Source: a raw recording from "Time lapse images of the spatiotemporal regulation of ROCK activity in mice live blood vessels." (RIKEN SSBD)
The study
Subcutaneous arterioles of living mice were imaged by two-photon microscopy before and after focal laser ablation, a model of vasospasm. Mice expressed FRET biosensors for ROCK, ERK or PKA, or a calcium sensor in smooth muscle; some received fasudil, hexamethonium, atropine or PBS.

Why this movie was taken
It is one of several PBS (vehicle control) recordings with the ROCK sensor. Top: grey, total sensor fluorescence (structure, not activity); blue, second-harmonic signal of collagen or striated muscle (inferred). Bottom: FRET/CFP ratio relative to baseline, blue 0.8 through cyan, green 1.05 and yellow to red 1.3 (higher = more ROCK activity); dim where signal is weak, grey where a detector saturated. One optical plane, 145 x 36 µm, 39 frames 5.01 s apart, 0 to 190 s. Frames 1-10 are baseline; 11-14 are black (no images). Ablation fell in this pause, at an unrecorded moment; imaging resumes at frame 15 (69 s). No target position is given. The sensor is not specific to smooth muscle, and the uncalibrated ratio is unreliable in burned tissue and flowing blood. Focus and motion are uncorrected, and focus shifts alone can change the ratio by several percent.

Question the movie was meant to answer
Do the vessel's shape and the ROCK sensor ratio differ before and after focal laser ablation in a vehicle-treated mouse, and if so where and when?

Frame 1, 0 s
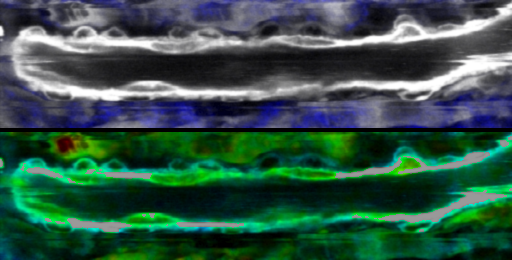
This is a small subcutaneous arteriole in a living mouse, cut lengthwise by the optical plane. Endothelium lines its lumen, and smooth muscle cells wrap around it and set its calibre. In smooth muscle, calcium activates myosin light-chain kinase, while RhoA-ROCK signalling inhibits myosin phosphatase, so contraction can be sustained at a given calcium level (PMC4033950). The experiment asks whether focal laser injury makes the vessel constrict and changes ROCK activity, here with only vehicle given.

At this baseline moment the vessel is open: its two walls run roughly parallel around a lumen about 10 µm wide, with faint streaks probably left by moving blood. Lens-shaped swellings in the wall are probably endothelial cell bodies bulging around their nuclei, and the small rings outside it are probably smooth muscle cells in cross-section, though the sensor alone cannot identify either. The wall closes at one end, probably where the vessel bends out of plane.

The ROCK ratio is mostly near or slightly below 1, nearer 1.05 in the swellings and lower in the outer rings. Such differences may reflect cell type or optics rather than activity. Much of the brightest wall saturates the detector, so ROCK cannot be read there.

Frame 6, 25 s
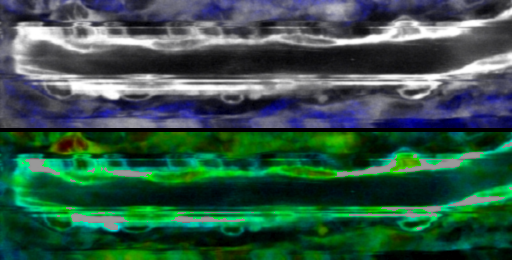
The arteriole is holding its resting calibre, with no sign of sustained constriction or dilation over these 25 s of baseline. The lumen looks narrower now and the wall on one side thicker and striped, but the vessel had nearly its starting outline at 15 s. The outer rings along the opposite wall are also drawn out into columns. Tissue moving during the line-by-line scan, probably with breathing, explains this better than smooth muscle contracting and relaxing, so a single frame's diameter is a poor measure of tone.

The ROCK ratio is also steady where it can be read: the presumed endothelial swellings stay near 1.05 and the outer rings slightly lower. A small structure outside the wall stays near the top of the ratio scale throughout, so its high value precedes injury; its identity is unclear. A response to ablation would have to outlast this movement and exceed these fluctuations.

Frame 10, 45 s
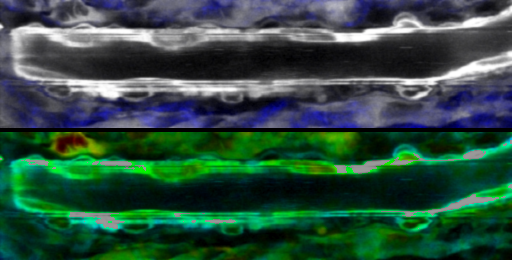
The arteriole ends its baseline with no sustained change in tone. Its lumen looks wider than at 25 s, but the apparent width swings between about 8 and 13 µm from one frame to the next: widest at 30 s, narrow again at 35 s, then open. A single scan cannot be trusted as a diameter, because the same motion flattens the outer rings and hides or reveals wall cells. A presumed endothelial swelling stands out whole at 35 and 40 s but is cut to a shallow bulge at 30 and 45 s, so the cell is probably not changing shape.

ROCK signalling shows no trend either. The swellings on both walls stay at or slightly above 1.05, the outer rings nearer or below 1, and the small structure outside the wall remains high. This is the last image before the pause for ablation. Constriction would have to hold the lumen below this range over several frames, and a ROCK response would have to appear in the same, unsaturated cells.

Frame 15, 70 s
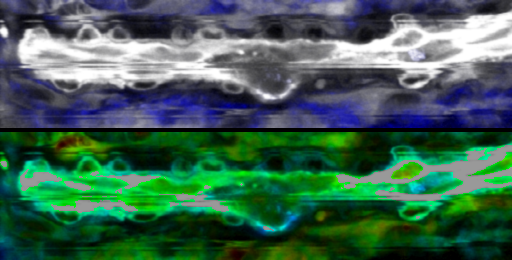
The arteriole has constricted, with its lumen almost gone in the first image after ablation. The wall outline, without the outer rings, has narrowed from about 16 to 12 µm toward the closed end and from about 15 to 7 µm beyond the injury, and elongated cell bodies, probably endothelial, fill the former lumen. One wall has moved 4-6 µm inward while the other has hardly shifted. The presumed smooth muscle cells along both walls stand out as fuller rings than the shallow domes of baseline, as shortening around the vessel would make them. Rings remain on both sides and the surrounding tissue, including the small high-ratio structure outside, looks much as before, so a large focus shift is unlikely. The collapse still needs to persist.

Along the wall that moved inward, one stretch has stayed out as a speckled, bright-rimmed pouch, probably the injury site. Its floor lies only 1-2 µm outside the baseline wall, so it looks less like a swelling than a segment that failed to contract. Its rim reads low, but burned tissue makes that unreliable as ROCK inhibition.

No general ROCK rise accompanies the narrowing: readable wall and muscle rings stay near 1.0, with only a slight rise in tissue next to the pouch. Calcium could drive early contraction without one, though saturation hides much of the wall and the pause hides the onset.

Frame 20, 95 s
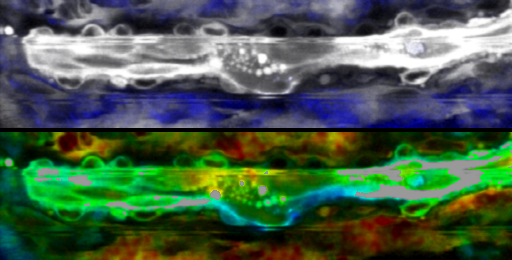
The arteriole stays constricted while the injured region and the tissue around it change. No open lumen returns through 95 s, when only a thin dark slit appears beside the pouch, so the collapse has outlasted any baseline swing and is probably real. It does not deepen toward the closed end, so most of the narrowing preceded imaging. The pouch stays out between narrowed segments, perhaps because its damaged muscle cannot contract.

Inside the pouch, one or two bright specks at 70 s become a cluster of spheres up to about 3 µm across by 80 s. They could be platelets sticking to injured wall or blebs shed by dying cells. The presumed smooth muscle ring beside the pouch was hollow at 70 s; by 80 s its interior has filled and its outline is lost. Its ratio then falls, as might happen if the cell's internal barriers failed, so it is probably injured or dying.

From 75-80 s the ratio rises in the tissue on both sides of the vessel, strongest near the pouch, where it climbs about 0.2 within 30 s. The wall opposite the pouch follows, reaching about 1.1-1.2, and the outer muscle rings gain only about 0.05, to 1.0-1.07. The pouch rim and wall beyond fall to about 0.9. This graded, opposite pattern argues against uniform drift. It could be ROCK activation by wound signals, but injury optics could contribute, and the rise is not specific to muscle.

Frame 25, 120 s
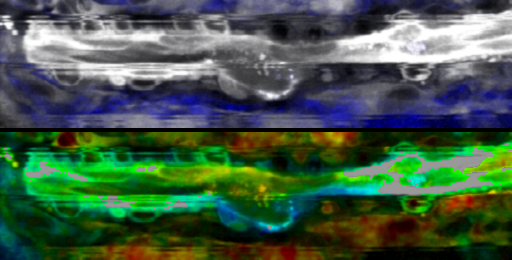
The arteriole's constriction is easing on one side of the injury, toward the end where the wall closes. From 100 s, a dark gap reappears there between the wall cells and lasts through every scan, reaching about 3-4 µm, well short of the baseline lumen. The wall outline widens with it, from about 12 to 14 µm against about 16 µm before injury, which fits partial relaxation of the muscle better than endothelial bodies merely shifting out of plane. The presumed smooth muscle rings are still rounded, so they have not relaxed fully. Beyond the pouch, the vessel stays closed.

The spheres in the pouch progressively fade and thin out, while bright grains become more evident along its rim. Flow may be clearing them or damaged blebs losing sensor; focus could contribute. Beside the pouch, the filled muscle cell becomes a smooth, rounded body reading about 0.9, probably a dying cell. The pouch itself does not shrink.

The ROCK ratio stays near 1.1-1.2 in the wall opposite the pouch, including an elongated cell body beside it, while the rim stays low. In the surrounding tissue the rise levels off at about 1.2, and the outer rings drift back toward 1.0. These separate time courses make a purely general shift less likely, but do not exclude injury or focus effects.

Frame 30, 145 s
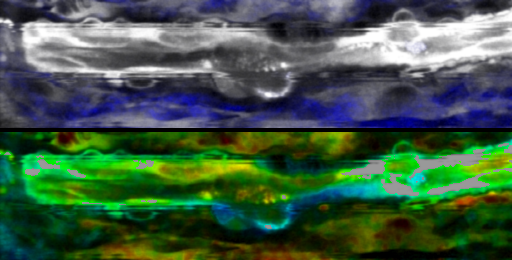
The arteriole's partial reopening holds on the side of the injury nearer its closed end. The dark gap there persists in every scan at about 3-5 µm, slightly wider than before but still well below the baseline lumen, and the wall outline holds at about 14 µm. The presumed smooth muscle rings are still rounded at 130 and 140 s, so their contraction has probably not fully relaxed. Their flattening now matches the earlier motion artefact. Beyond the pouch, no open lumen returns.

The pouch's spheres keep dwindling, more slowly than before, and most of what remains is a row across its mouth, between brighter grains at its edges. Platelets or cell debris held at the injured surface could do this, but flow itself is not visible. The filled, low-ratio muscle cell beside the pouch does not regain its ring form, consistent with lasting damage.

The ROCK ratio stays near 1.1-1.2 in the wall opposite the pouch, while the wall beyond the pouch stays low, at about 0.9. That could be lower ROCK activity, but cell damage or altered optics is equally plausible. The surrounding tissue has begun to fall back from its peak, so its response is transient where the wall's is held. Signalling in the two compartments may therefore decay differently, though neither is proven to be ROCK.

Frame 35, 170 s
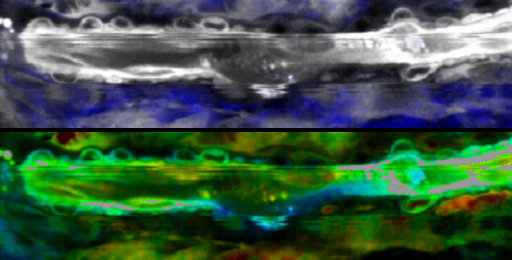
The arteriole is still partly constricted, with slow reopening on the closed-end side of the injury. The gap there measures about 5-6 µm in the clearer scans, slightly wider than before, though motion distorts one wall or the other in each scan. The presumed smooth muscle rings are rounded again at 150, 155, 165 and 170 s, suggesting their contraction persists. Beyond the pouch, elongated cell bodies, probably endothelial, still fill the narrow segment.

The gap runs directly into the pouch, so the two probably share a lumen. At their junction, dark rounded patches a few µm across recur from 160 to 170 s. They could be unlabelled blood cells held in slow flow, or merely shadow. The pouch's spheres appear fewer but remain, consistent with lodged platelets or debris.

The ROCK ratio stays near 1.1-1.2 in the wall opposite the pouch, while the rim and wall beyond it stay low. The surrounding tissue, in contrast, keeps sinking toward baseline, from about 1.2 at its peak to 1.13-1.15, and the muscle rings read about 1.0. The wall's stable split across the injury fits local damage at least as well as regulated signalling.

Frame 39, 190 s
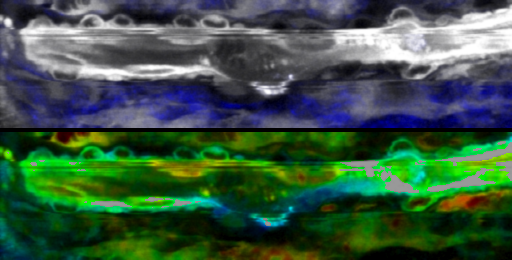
The arteriole ends the recording still partly constricted. On the closed-end side, the gap has crept up to about 6 µm, against about 10 µm before ablation, and the wall outline is about 14-15 µm against 16. The presumed smooth muscle rings are round again at 185 and 190 s after motion distorted them, and the segment beyond the pouch remains closed, so contraction has probably lasted about two minutes. The pouch persists, as does the filled muscle cell beside it, and dark patches remain at its entrance, perhaps trapped blood cells. Its spheres have become sparse and faint, though some remain, so clearance or fading is incomplete.

The raised ROCK ratio, about 1.1-1.2, lies mainly in elongated, probably endothelial, cells near and opposite the pouch, with smaller gains in similar cells farther along. Readable muscle rings are near 1.0, and the surrounding tissue has lost about half its earlier rise. This movie therefore shows lasting narrowing without a lasting ROCK rise in the readable muscle. Resting ROCK activity could still support contraction, or saturated wall could hide a rise, and injury or focus may explain the local differences.

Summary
An arteriole's calibre is set by the smooth muscle around its endothelium: calcium triggers contraction, and RhoA-ROCK signalling can sustain it by inhibiting myosin phosphatase (PMC4033950). From 0 to 45 s this vessel stayed open, its lumen usually about 10 µm wide, with tissue motion swinging single scans between about 8 and 13 µm. When imaging resumed after ablation (about 70 s), the lumen had almost vanished, the wall outline had narrowed by about a quarter to a half, and the presumed muscle cells were rounded, probably by contraction. One stretch of wall, probably the injury site, stayed out as a pouch close to the baseline wall position. It held many spheres, up to about 3 µm across, by 80 s, which then dwindled. A muscle cell beside it filled in, lost its ring form and read low, probably dying.

From 100 s, a gap returned on the side toward the closed end and the wall outline widened. The gap grew slowly from about 4 µm to about 6 µm by 190 s, while the segment beyond the pouch stayed closed. From 75-80 s the ratio rose in surrounding tissue, most near the pouch, peaked at about 1.2 near 100 s and then fell about halfway back. The wall opposite the pouch rose to 1.1-1.2 and stayed there; the pouch rim and wall beyond fell to about 0.9. Readable muscle rings rose by about 0.05, then returned to about 1.0.

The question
The movie answers partly. Vessel shape clearly differs: frames 1-10 (0-45 s) show an open lumen, whereas frames 15-39 (about 70-190 s) show narrowing and the pouch, with partial reopening on one side from frame 21 (100 s). The onset is lost in the pause. Surrounding tissue stays in nearly the same plane, so focus is unlikely to explain the collapse.

The ROCK ratio differs from frames 16-17 (75-80 s): higher in surrounding tissue and in the wall opposite the pouch, lower along its rim and the wall beyond. The rise is graded around the injury and follows different time courses in tissue, endothelium-like cells and muscle, which argues against uniform drift. Whether it reflects ROCK activity is unresolved, because injury and saturation interfere. Readable muscle shows no lasting increase. Two other vehicle vessels and one control vessel also narrowed by the first image after ablation and later reopened to differing degrees, so the constriction is reproducible. Without an unablated vessel or drug comparison, this movie cannot show what PBS or ROCK contributes.

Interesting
1. The injured wall stays out while neighbouring segments narrow. Its floor lies only 1-2 µm beyond the baseline wall, so killed muscle probably fails to contract rather than ballooning. I am fairly sure of this, but unsure whether the spheres are platelets or blebs. Platelet labelling (anti-GPIb), a cell-death dye and z-stacks would test this.

2. Reopening is one-sided. Beyond the pouch, the closed segment also contains a patch in the second-harmonic channel, absent at baseline. A similar patch marks the burned wall in another vehicle recording, so this segment may carry separate damage; spreading contraction or tilting out of plane are alternatives. Confidence is low to moderate. Volumetric imaging with a plasma dye, calcium imaging and a recorded target position would help.

3. The lasting ratio rise lies mainly in elongated, probably endothelial, cells rather than readable muscle rings, and similar cells also rise late in another vehicle vessel. In cultured endothelium, thrombin activates RhoA and phosphorylation at the ROCK site of myosin phosphatase (PMC10717653), so wound signals could act this way. Confidence is low to moderate, as optics could contribute. Cell-specific sensors, a non-responsive sensor and fasudil could separate these.

4. The surrounding tissue gives the largest and earliest rise, then partly recovers. A signal spreading from the wound is possible, as is altered fluorescence near the burn. Confidence is low. The same non-responsive sensor would tell them apart.

